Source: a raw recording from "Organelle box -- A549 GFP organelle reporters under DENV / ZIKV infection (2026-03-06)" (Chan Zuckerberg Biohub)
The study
Live A549 human lung adenocarcinoma cells, each well carrying one GFP-tagged organelle marker, were imaged in 3D every 6 h on a spinning-disk confocal in two uninfected wells, one Dengue-virus well and one Zika-virus well. Filming began a few hours after virus was added to the infected wells; no dose is given.

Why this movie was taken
It is one uninfected control field (well A1) among 18 control, 9 Dengue and 8 Zika fields with this marker, collected for comparison across conditions; it was not chosen for any event. Left: GFP-tagged MAP4, a marker for microtubules, as a maximum projection that may not span the whole cell depth, shown with gamma 0.7 and fixed contrast; the brightest parts can saturate. Right: label-free phase of the same field, one plane. There are only 4 frames, at 0, 6, 12 and 18 h after the first; 0.353 µm per pixel. Cells can move, divide or detach unseen between frames. No correction for bleaching, drift or focus was added. Machine-predicted nucleus and membrane channels are not shown.

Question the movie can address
Without virus, what do the MAP4 signal, cell shape and cell number look like at each time point, and what, if anything, differs between them?

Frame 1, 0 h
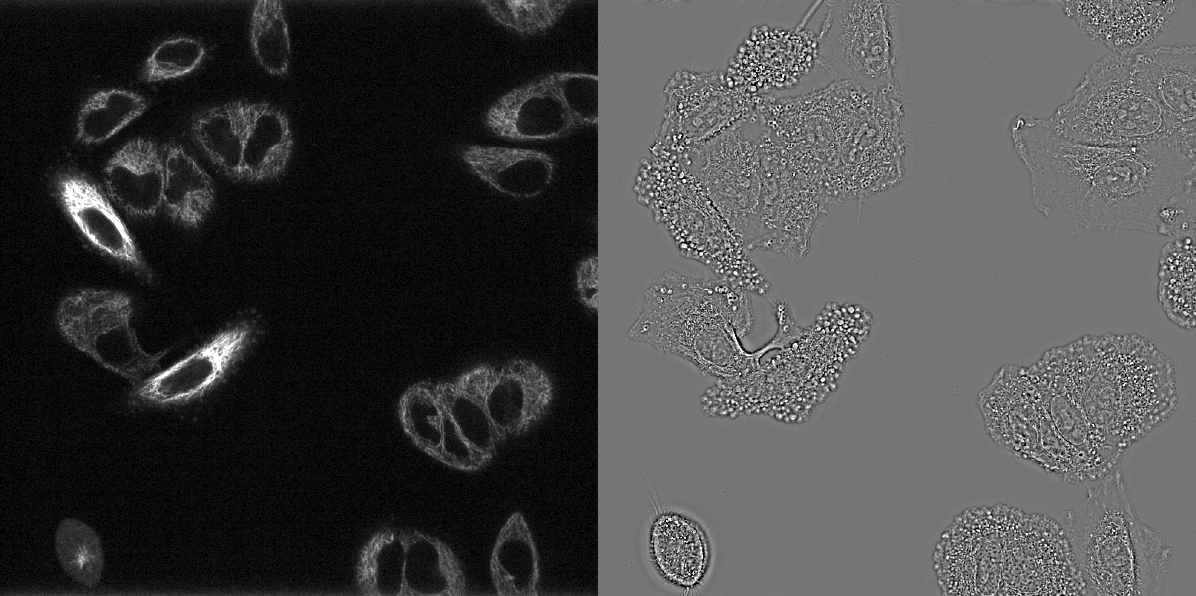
These A549 cells, flat lung-derived epithelial cells, rely on microtubules to position organelles, carry cargo and build the spindle at division. MAP4 binds along the microtubule lattice and stabilises it, so GFP-MAP4 outlines the network, although its intensity also depends on how much tagged protein each cell holds. Dengue and Zika viruses are known to reorganise the cytoskeleton around their replication sites; this uninfected field shows how much arrays, shape and cell number vary without virus.

At the start, about 20 cells sit in small islands with open substrate between them. Most are in interphase: their filaments form a dense meshwork around a dark nucleus, often heaped on one side, where the organising centre probably lies. Two elongated cells are much brighter, probably from higher tagged-protein levels, since their arrays are otherwise intact. The phase footprints reach beyond the MAP4 signal, perhaps because the projection misses the thin periphery. Many cells, including both bright ones, carry rounded surface bumps, probably blebs, so blebbing here needs no virus.

One isolated, compact cell has hazy MAP4 around a single bright focus, with thin fibres trailing from its edge. It has probably rounded for mitosis, when phosphorylation is known to weaken MAP4 binding, but a poorly attached cell remains possible.

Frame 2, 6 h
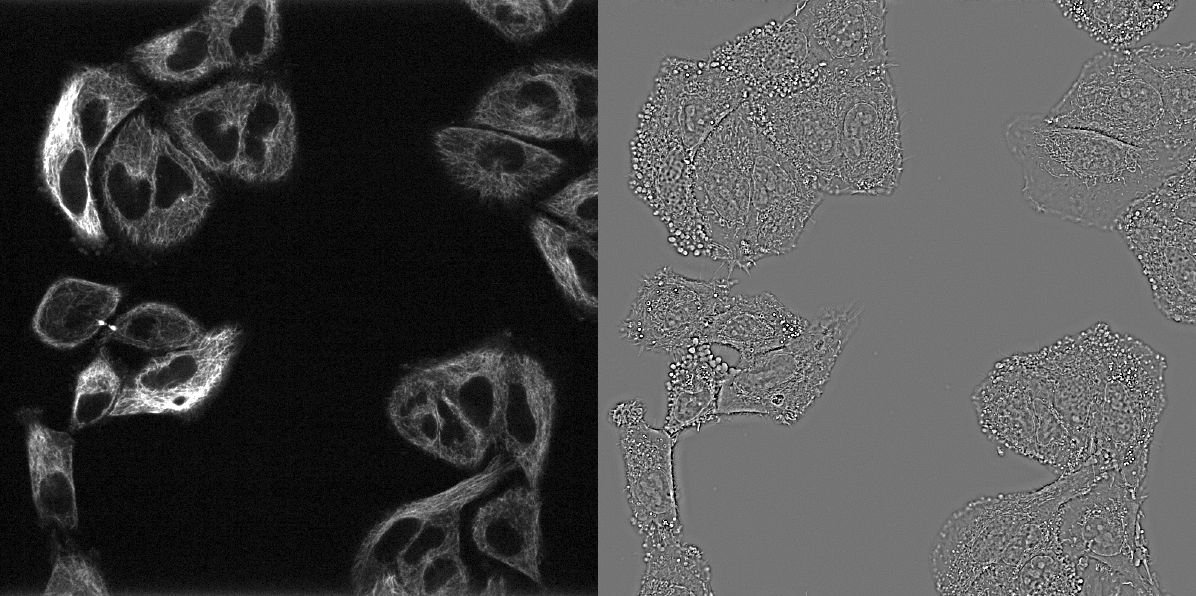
At least one division is in its last stage: two daughters remain joined by a midbody, seen as two intense MAP4 spots flanking a narrow gap. In other cells these spots are tightly bundled microtubules, and the gap is the protein-packed centre that excludes label, awaiting abscission. They probably come from the dim cell that sat here; their sparse, edge-weighted filaments fit arrays still rebuilding after mitosis.

The isolated compact cell is gone, and two spread cells with ordinary meshworks lie nearby. That fits completed mitosis, but migration or detachment could also explain it. Cell number has risen from about 23 to 29, though cells crossing the field edge blur the count.

MAP4 meshworks now fill about three quarters of the cells' phase footprint, up from half, yet the cells have not clearly spread: the upper-left island's outline grew only about 5%, and footprint per cell did not rise. Other fields with this marker, one of them dengue-infected, widen in the same way. The cells' thin margins are therefore probably better captured, through a shift in imaged depth or flattening within unchanged outlines. The lower bright cell's array has opened out and most of its surface bumps are gone. Blebbing persists on the upper bright cell and on a small cell now beneath the daughters, so it varies between uninfected neighbours.

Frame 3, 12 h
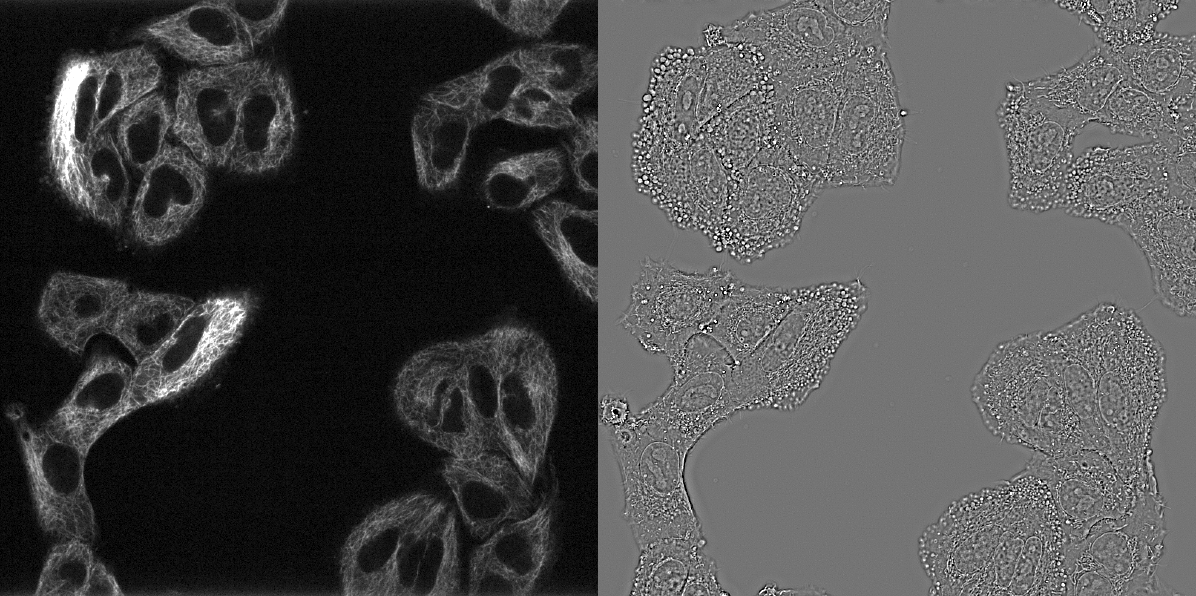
The two daughters have probably completed abscission and returned to interphase. The paired midbody spots are gone, and the sparse, edge-weighted filaments have become a mesh surrounding each nucleus. The cells remain side by side, so separation of their cytoplasm has not made them disperse. This supports the earlier reading that their arrays were still rebuilding.

The small blebbing cell beneath them has lost most of its bumps and spread toward the cell below, linking the two groups. The lower bright cell is still bright but narrower, and bumps line its free edge again, so blebbing here probably comes and goes. Bumps also crowd the margin of the upper-left island, where the upper bright cell's dense filaments still follow the outer edge; saturation hides their detail.

The island by the right edge has been rebuilt. A single cell with a broad, thin skirt lay along its margin at 6 h; two narrower cells, each with its own nucleus, now occupy that ground, and a gap has opened beside them. Nuclei visible in this island rise from about five to seven. Division would explain this, but cells could also have crawled in from beyond the field, and no spindle or midbody was caught. Across the field the count is about 31, against 29 at 6 h.

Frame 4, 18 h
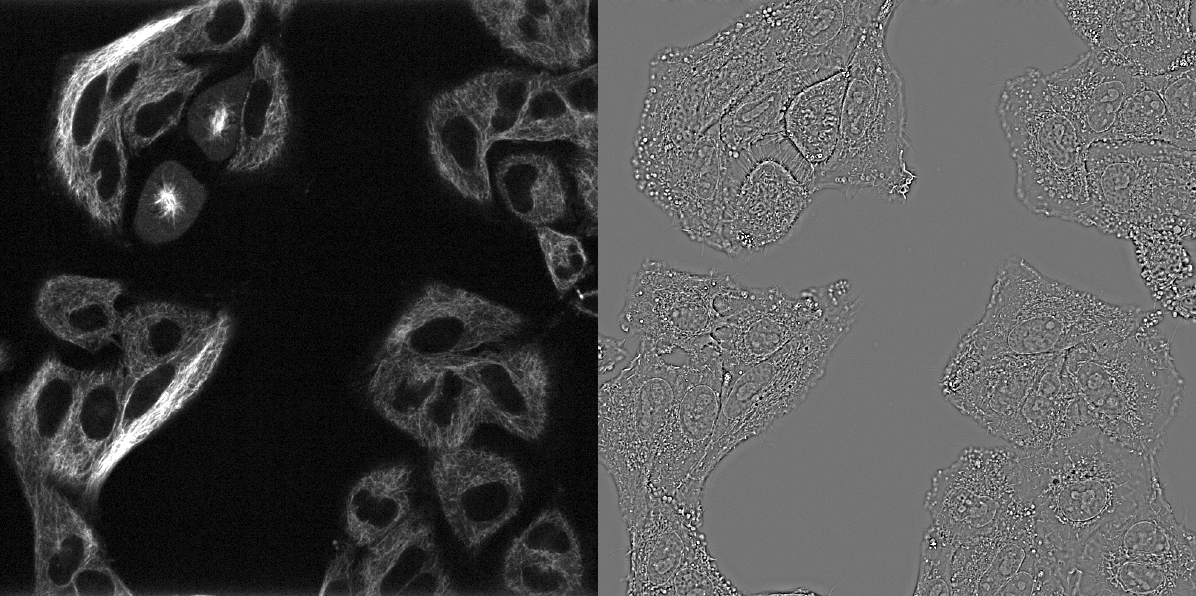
Two neighbouring cells in the upper-left island are now in mitosis, which shows that uninfected cells are still cycling at 18 h. Each has replaced its interphase mesh with a compact, radiating MAP4 array, about 12 µm long in the lower cell. The dark nuclear outline is gone and faint MAP4 fills the cell body, as expected once the nuclear envelope breaks down and mitotic phosphorylation frees part of the MAP4. The arrays show no clear pair of poles, so these are probably prometaphase spindles or spindles seen end-on; a monopolar spindle cannot be excluded. In phase the lower cell has rounded up and fine fibres span to its neighbours, probably retraction fibres that preserve its attachments.

Both bright cells now carry long, parallel microtubule bundles along the island margins, and the upper one has fewer bumps. The earlier daughters remain in interphase, with a wider gap between them. By the right edge, a small, heavily bumpy cell now lies close to where a broader, smoother one was, pressed against a second bumpy body. Short, intense MAP4 segments lie beside its tapered tip, so the two may be daughters finishing cytokinesis, although the paired spots and narrow gap seen at 6 h are not resolved here. Contraction, stress or early death remains possible, and such shapes occur without virus.

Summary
Microtubules organise the cytoplasm of A549 cells between divisions and are rebuilt into spindles at mitosis; GFP-MAP4 reports both states. At 0 h, about 23 cells formed loose islands, mostly with interphase meshworks around unlabelled nuclei, and many carried surface bumps. By 6 h the visible meshworks reached closer to the cell margins, although island outlines had grown little. Two daughters were still joined by a midbody, which was gone at 12 h, when both had interphase meshes. By 12 h the right-hand island had gained about two nuclei, through unseen division or arrival. Between 12 and 18 h, two neighbouring cells exchanged their meshes for compact, radiating arrays in hazy cytoplasm, so they had entered mitosis. Their resemblance to the isolated cell at 0 h strengthens the reading that it was mitotic, and two spread cells lay near its position at 6 h. The two brightest cells fluctuated in blebbing, and by 18 h the bright region of each island ran as long bundles along its outer margin.

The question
The movie answers this partly. All four frames show mostly interphase meshworks, with large cell-to-cell differences in intensity. Mitotic forms appear at 0 and 18 h, and a midbody at 6 h. Counted cells rise from about 23 to 29, 31 and 34, but edge crossings and overlap make this approximate, and division cannot be separated from migration. The cell-covered area grows by about 40% over 18 h, roughly in step with the count, so footprint per cell shows no lasting rise. MAP4 signal does change: between 0 and 6 h its share of the footprint rises from about half to three quarters and its mean signal over the footprint by roughly half, then both level off and dip slightly at 18 h. Intensity within labelled areas rises much less, by about a sixth. Three other control fields and one dengue field show the same early rise, so it is not peculiar to these cells; imaged depth, cell flattening and true MAP4 gain cannot be separated here. One field cannot define the uninfected range or show any viral effect.

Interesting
1. The two mitotic cells at 18 h both have radial arrays without clear paired poles. They may be in prometaphase, seen end-on, or monopolar, perhaps from excess tagged MAP4. I am confident of mitosis but not of spindle type. The original z-stacks, centrosome and DNA labels, and imaging every few minutes would decide.

2. Parallel microtubule bundles line the islands' free margins, most strongly in the brightest cells at 12 and 18 h. Cells may align microtubules along a curved edge under tension, or high MAP4 may bundle them. The alignment is clear; its cause is not. Compare edge and interior cells at matched MAP4 level, and use untagged cells stained for tubulin.

3. Surface bumps move between cells. They leave the lower bright cell by 6 h and return by 12 h, and they crowd the upper-left margin at 12 h; heavily bumpy ground still falls from about 30% of the cell area at 0 h to 13% at 18 h. Recovery from handling could contribute, but other control fields show no steady decline, so local changes in cortical tension are at least as likely. Confidence is moderate, because phase is one plane and some bumps could be internal vesicles. A membrane dye, mock handling at staggered times and myosin inhibition would test it.

